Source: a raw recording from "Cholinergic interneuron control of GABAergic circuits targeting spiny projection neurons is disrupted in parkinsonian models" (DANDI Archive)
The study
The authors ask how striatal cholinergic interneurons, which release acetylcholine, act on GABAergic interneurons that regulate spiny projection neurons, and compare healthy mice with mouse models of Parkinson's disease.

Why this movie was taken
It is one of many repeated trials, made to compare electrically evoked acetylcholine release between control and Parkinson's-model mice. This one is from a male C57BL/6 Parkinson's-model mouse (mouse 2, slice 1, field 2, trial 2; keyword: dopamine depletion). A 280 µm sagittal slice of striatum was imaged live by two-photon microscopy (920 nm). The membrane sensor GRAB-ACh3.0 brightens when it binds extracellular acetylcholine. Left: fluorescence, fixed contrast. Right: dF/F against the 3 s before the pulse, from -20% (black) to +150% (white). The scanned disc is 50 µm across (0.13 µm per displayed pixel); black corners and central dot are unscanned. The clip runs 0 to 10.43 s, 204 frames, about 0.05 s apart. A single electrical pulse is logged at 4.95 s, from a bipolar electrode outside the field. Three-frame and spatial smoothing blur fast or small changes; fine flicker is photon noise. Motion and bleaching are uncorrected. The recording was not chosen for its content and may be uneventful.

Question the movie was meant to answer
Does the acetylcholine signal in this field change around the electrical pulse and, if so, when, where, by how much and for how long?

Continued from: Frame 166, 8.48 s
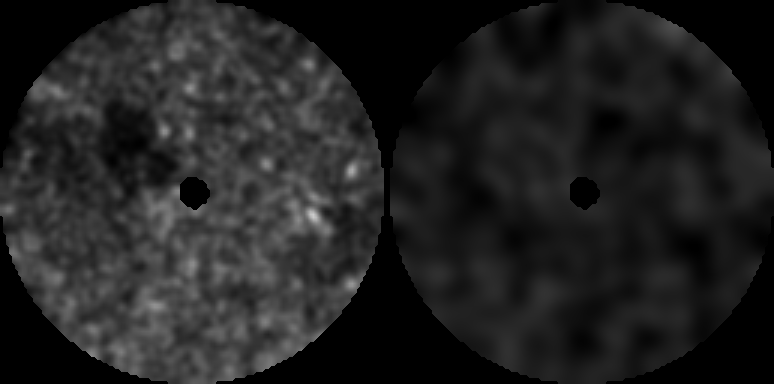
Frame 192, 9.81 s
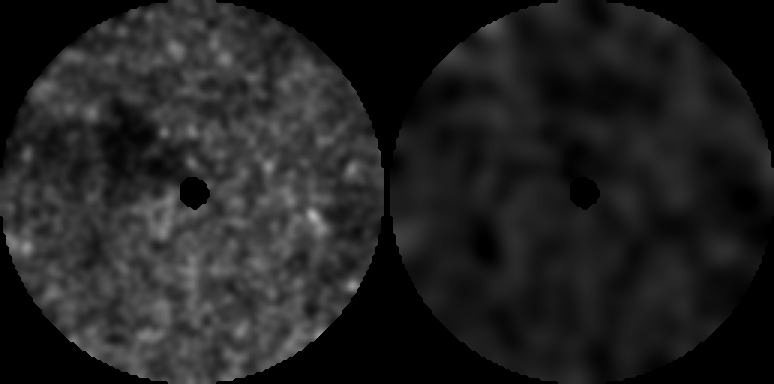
Acetylcholine in this patch remains at about its resting level from 8.48 to 9.81 s, nearly 5 s after the pulse, so the cholinergic axons' single evoked release still has no detectable late phase. dF/F across the neuropil averages about 3 to 3.5% below the reference, slightly lower than a second or two earlier. The slow drift that began at rest before the pulse is enough to account for this, so bleaching is more likely than lower tonic acetylcholine, though the sensor alone cannot exclude the latter.

A faint band, roughly +10 to +20%, appears near the lower and outer border of the sensor-poor gap at 9.15 s. A broader one lies there at 9.35 s, and both are gone by 9.61 s. Spontaneous release from a few varicosities could be that brief, but the band changes shape, is no stronger than patches in other quiet frames and lies where sensor is sparse, so noise or a slight tissue shift is more likely. The gap and kinked structure keep their places, with no sign of lasting damage or swelling in the neuropil after the pulse.

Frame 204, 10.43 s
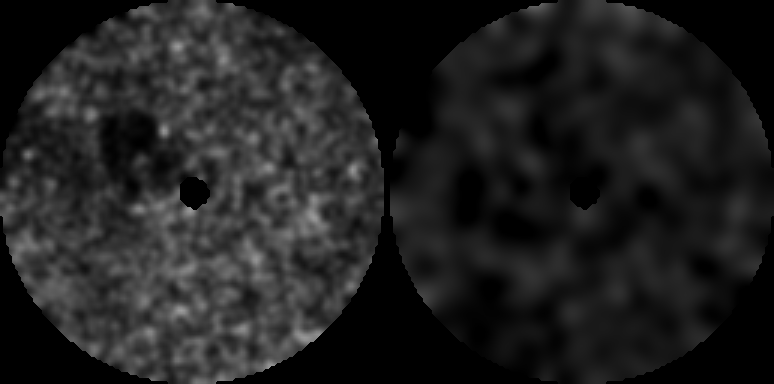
Acetylcholine in this patch stays near its resting level to the end of the recording, about 5.5 s after the pulse, with no late release from the cholinergic axons. dF/F has slipped to about 4.5% below the reference, completing a slow fall from about 1.5% below at 6 s that continues the drift seen before the pulse; bleaching probably explains it. The stronger dips beside the sensor-poor gap at 10.43 s and the fainter kinked structure come with coarser grain everywhere, probably because the last frame has fewer neighbours to smooth with, so they do not show local loss of acetylcholine.

Taken together, the axons answered one pulse with one field-wide release: the sensor signal peaked at about +90 to +105% within about 0.1 s, had halved by about 0.25 s and was essentially gone within a second. Synchronised release followed by rapid clearance, by acetylcholinesterase and diffusion, explains this, with sensor unbinding and smoothing probably shaping the decay. Whether dopamine depletion altered its size or duration needs control slices and repeated trials.

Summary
Striatal cholinergic interneurons spread acetylcholine through densely branching axons, and acetylcholinesterase and diffusion clear it; GRAB-ACh3.0 on the neuropil's membranes reports what remains outside cells. From 0 to 4.78 s the patch showed no release event, only photon-like flicker on a smooth loss of light, from about +7% to -3% of the reference, that is probably bleaching. Any spontaneous release was too small, scattered or steady to detect.

Around the pulse logged at 4.95 s, acetylcholine rose across nearly the whole neuropil. The signal began climbing at 4.88 s because smoothing pulls it earlier; other recordings of the series start in the same frame, so the release is locked to the pulse. It peaked near +100% in the inner neuropil at 4.98 s and at about +90% over the whole disc at 5.04 s. The pulse probably fired many overlapping axons together. The sensor-poor gap, perhaps an unlabelled cell body or vessel, responded least, near +20 to +40%.

The signal fell to about half its peak by 5.15 s at the centre and 5.20 s over the whole disc, and was near rest by 5.55 to 5.81 s. Enzymatic clearance and diffusion probably ended the transient, while sensor unbinding and smoothing shaped its visible decay. No second burst followed through 10.43 s.

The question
Yes: acetylcholine signal rises clearly around the pulse. The earliest change is at 4.88 s, with a steep climb at 4.93 s and a peak of about +95 to +105% in the inner neuropil at 4.98 s. The rim trails by about one frame on both the rise and the fall, in this and other recordings, as a scan that visits the rim first would produce. The response exceeds half-maximum for roughly 0.26 s, decays with an apparent time constant near 0.2 s, and is essentially over by 5.81 s.

The movie answers when, how much and how long clearly at field scale, within the limits of smoothing. It answers where only partly, because local differences may reflect sensor density or unresponsive light. It cannot show an effect of dopamine depletion: two control fields of the series, both from one mouse, peaked lower (about +34% and +61%) and decayed more slowly (about 0.3 and 0.8 s), but fields differ widely and so few cannot establish a difference.

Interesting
1. No undershoot follows the transient (5.55 to 7.14 s): the signal does not drop below its level just before the pulse. The interneurons may not pause, or tonic acetylcholine may be too low for a pause to register. Confidence in the absence of an undershoot larger than one or two percent is moderate, in its cause low. Cell-attached recording during imaging would separate these, and a muscarinic antagonist that blocks this sensor would help show how much resting signal is acetylcholine.

2. The neuropil loses light throughout: about 10% before the pulse, then from about -1.5% at 6 s to -4.5% at the end. The loss starts before the pulse and a similar opening fall occurs in control recordings, so bleaching is the likeliest cause; lower tonic release is not needed. Confidence is moderate. Interleaved trials without a pulse would test bleaching, and blocking M2/M4 receptors, with appropriate sensor controls, would test autoreceptors.

3. The steady bright structures respond unevenly. The core of the kinked structure and a bright point near the far rim reach only about +50 to +60% while the neuropil around them reaches about +90%, yet the arm of the kinked structure doubles in brightness. Unresponsive light, such as autofluorescent debris or sensor inside cells, is likelier than uneven release. Confidence in the difference is moderate to high, in its cause low. Imaging the same spots at a wavelength the sensor does not use, and saturating agonist, would show which light responds; labelled cholinergic axons would show whether varicosities match.

